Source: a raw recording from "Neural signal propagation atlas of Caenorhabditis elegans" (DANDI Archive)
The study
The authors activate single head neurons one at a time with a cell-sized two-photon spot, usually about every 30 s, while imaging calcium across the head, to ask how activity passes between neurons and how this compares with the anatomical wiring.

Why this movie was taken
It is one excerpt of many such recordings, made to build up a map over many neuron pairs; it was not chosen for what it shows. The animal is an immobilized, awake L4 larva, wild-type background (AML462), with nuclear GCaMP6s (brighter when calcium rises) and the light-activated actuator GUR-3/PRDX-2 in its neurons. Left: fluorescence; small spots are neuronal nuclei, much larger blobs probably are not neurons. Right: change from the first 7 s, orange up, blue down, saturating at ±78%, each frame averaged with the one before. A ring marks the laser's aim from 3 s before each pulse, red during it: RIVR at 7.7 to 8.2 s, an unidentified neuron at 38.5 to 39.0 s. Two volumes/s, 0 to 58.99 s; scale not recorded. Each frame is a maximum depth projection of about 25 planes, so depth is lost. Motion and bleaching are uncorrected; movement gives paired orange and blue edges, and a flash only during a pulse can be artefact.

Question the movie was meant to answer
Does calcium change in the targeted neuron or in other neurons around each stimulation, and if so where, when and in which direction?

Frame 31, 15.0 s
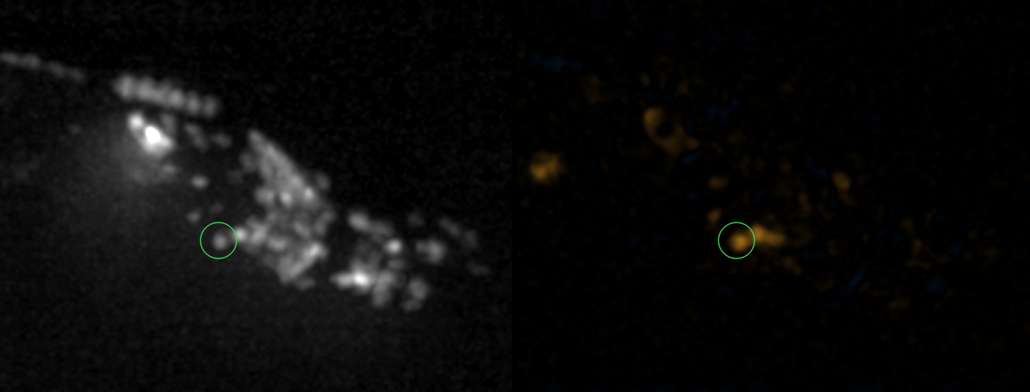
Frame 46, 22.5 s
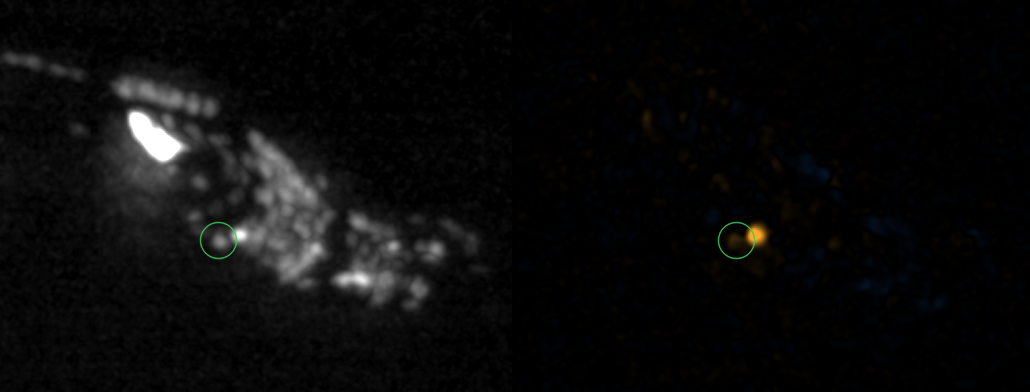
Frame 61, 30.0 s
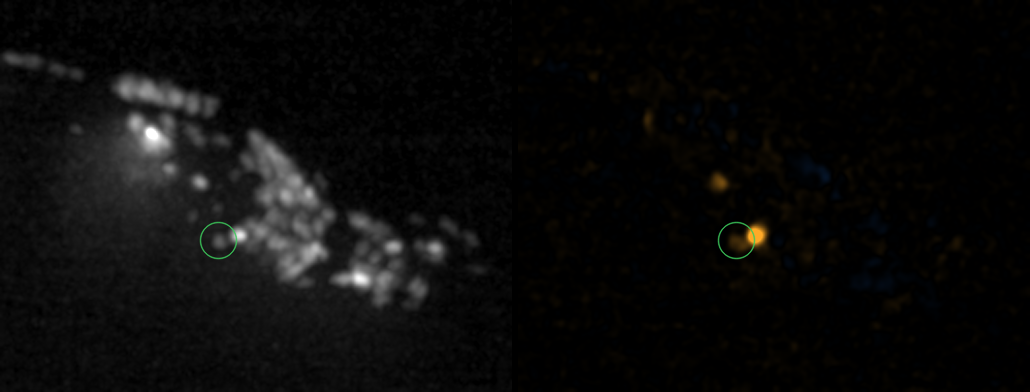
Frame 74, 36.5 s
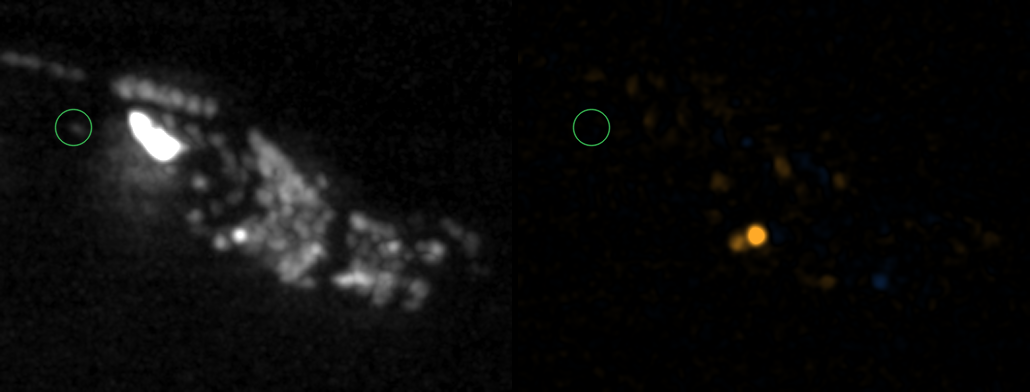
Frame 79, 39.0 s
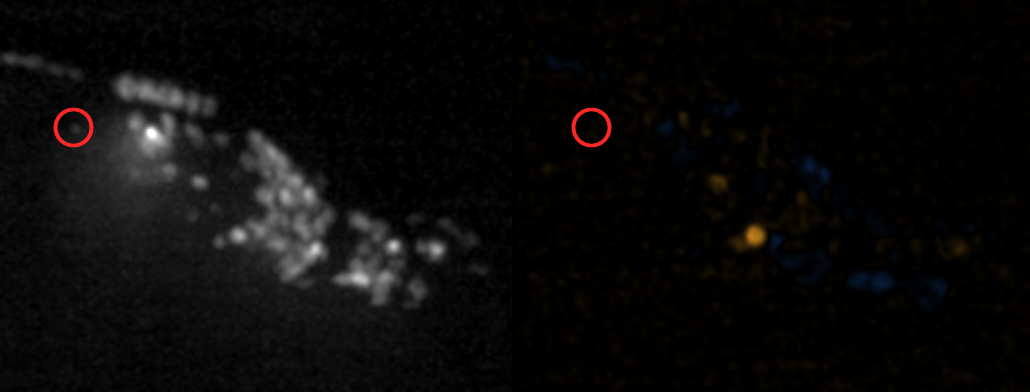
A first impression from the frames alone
A probably non-neuronal structure brightens twice for about 6 s, with onsets about 32 s apart. Seen: it switches on at 14.0-20 s and again at 46.5-53 s in the same place, in both kinds of volume, with no matching decrease beside it; it is larger than a neuronal nucleus. The onsets trail the two pulses by about 6 and 8 s. Known: intestinal cells have rhythmic calcium signals linked to defecation, with a period of tens of seconds in feeding animals, and neuronal transgenes can leak into gut. Inference: a large round nucleus-like patch could be an anterior intestinal nucleus carrying leaked GCaMP6s. A free-running gut rhythm would mimic pulse-locking because the pulses come at almost the same interval. A neuron-to-gut signal is the more exciting but less supported reading.

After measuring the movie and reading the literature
Large, probably gut, nuclei pulse near the brain
In two of six worm recordings made to study the brain, a pair of spots, the brighter one twice as wide as a neuron's nucleus, brightens together for several seconds at a time; they are probably gut cells, and whether the laser pulses influence them is unsettled.

What could not be tested comes first. No gut label or red channel was available, so the cell type is inferred. The full recordings were not available, so whether the laser matters is open.

What is seen: in worm 13 a round structure behind the brain, almost invisible at rest, brightens at 13.5 and 46.5 s and stays up 7-8 s, from 1.8 to 6.9 and 5.0 counts. It is about 2.2 times as wide as a typical neuronal nucleus and does not move. A dimmer patch brightens with it. Worm 43 has a patch of matching width with a dim synchronous neighbour. That makes 2 of 6 movies. A detector with ring areas masked found nothing in the other four, yet recovered 24 of 24 injected blobs there; their gut may be out of view.

Could the processing have made it? It is present in the left panel before dF/F and frame averaging, and in both sweep parities. The maximum projection discards depth, so axial movement is not fully excluded, but width stays at 22.9-27.4 px through five events; slight widening while fading counts mildly against me. The one-minute excerpt matters more: it shows one interval in worm 13, so no rhythm is established there.

Is it evoked? In worm 13, 2 of 2 pulses are followed at 5.8 and 8.0 s. Circular shifts give this in 1.3% of cases for a window chosen after seeing the data. Because the events and pulses have nearly equal spacing, these two lags are close to one observation. In worm 43 there are 4 rises for 2 pulses, and agreement with that window is at chance (p 0.35). Two of its rises follow the pulses by 18.8 and 18.5 s, so weak locking remains possible. I favour spontaneous pulses at about 75% for worm 13, with an evoked or reset signal at about 20%.

What is it? Large paired nuclei pulsing together fit intestine (about 70%); hypodermis or muscle remain possible. In worm 43 the pair lies beside what looks like a tail, of the same or another animal. Published leakage into nuclei identified as intestinal is for unc-119, not this rab-3 construct.

Nearest known: gut calcium waves every 45-50 s on food, very rare off food, and faster than 30 s with tyramine (PMC11774402). The source passages read do not mention the effect. What is left as new is modest: probable gut nuclei pulse visibly in some recordings made for neurons. Cause and mechanism are untested.

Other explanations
1) Pulse-evoked or pulse-reset signal in worm 13 (about 20%). For: 2 of 2 pulses followed at 5.8 and 8.0 s, none in the 13.5 s before; pooled over both worms 3 of 4 pulses are followed at 5.5-8.5 s (chance 1.4%, window chosen afterwards). Against: different targets, lags differ by 2.2 s, and with almost equal event and pulse spacing (33 and 30.8 s) the two lags are close to one observation; worm 43 alone is at chance (1 of 2, p 0.35) and has extra rises.
2) Large hypodermal or muscle nuclei (about 20%). For: unc-119 also labelled hypodermal nuclei. Against: synchronous slow pulsing of a pair fits gap-junction-coupled gut better (established knowledge).
3) Motion, focus or moving gut contents (about 5%). Against: fixed place; width 22.9-27.4 px through 5 events in two worms; worm 43 local shift at most 0.3 px, r -0.09 and 0.12. For: in several events the width grows slightly (up to 27.4 px) as it fades, and depth is lost.
4) Neurons (below 4%): main patch too wide; partner not sized.
5) Laser artefact (below 1%): begins seconds after the pulse and lasts 7-8 s.
6) Glow from the bright body nearby (below 2%): that body alternates every sweep, the patch does not; it is probably a GFP-marked coelomocyte, as the strain carries unc-122::GFP.

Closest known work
Nearest: PMC11774402 (opened by passage). Intestinal GCaMP6s shows 45-50 s waves on food, very rare waves off food, and with added tyramine high-frequency waves (period under 30 s) from several sites. Same: intestinal calcium pulses, including short intervals. Differs: gut-specific sensor, freely behaving young adults, added drug. Left as new: pulses of probable gut nuclei visible in 2 of 6 pan-neuronal recordings of immobilised worms.
PMC9374441 (opened by passage): regular int9 calcium in moving, defecating animals. PMC2409367 (opened by passage): 45-50 s period, posterior-to-anterior waves and some in the opposite direction. PMC7282515 (opened by passage): unc-119 promoter signal in nuclei identified as intestinal, by antibody, no calcium. PMC10542313 (opened, no match).

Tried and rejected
One-response-per-pulse as a rule: rejected in worm 43, not in worm 13. In-plane motion: rejected in both. The target-nucleus shift trace in a check is spoiled by the drawn ring after 35 s; ring pixels also contaminate checks. Those two searches were not clean negatives and are replaced by checks. A check stopped after two movies (injected blobs recovered 12 of 12); the rest ran in checks. A flash near 57 s in rec_16073328 is small and brief. Cross-correlation peaks at zero lag but is skewed toward the dim partner lagging in both worms: wave direction is unresolved. No paper found for unc-54 3'UTR gut leakage.

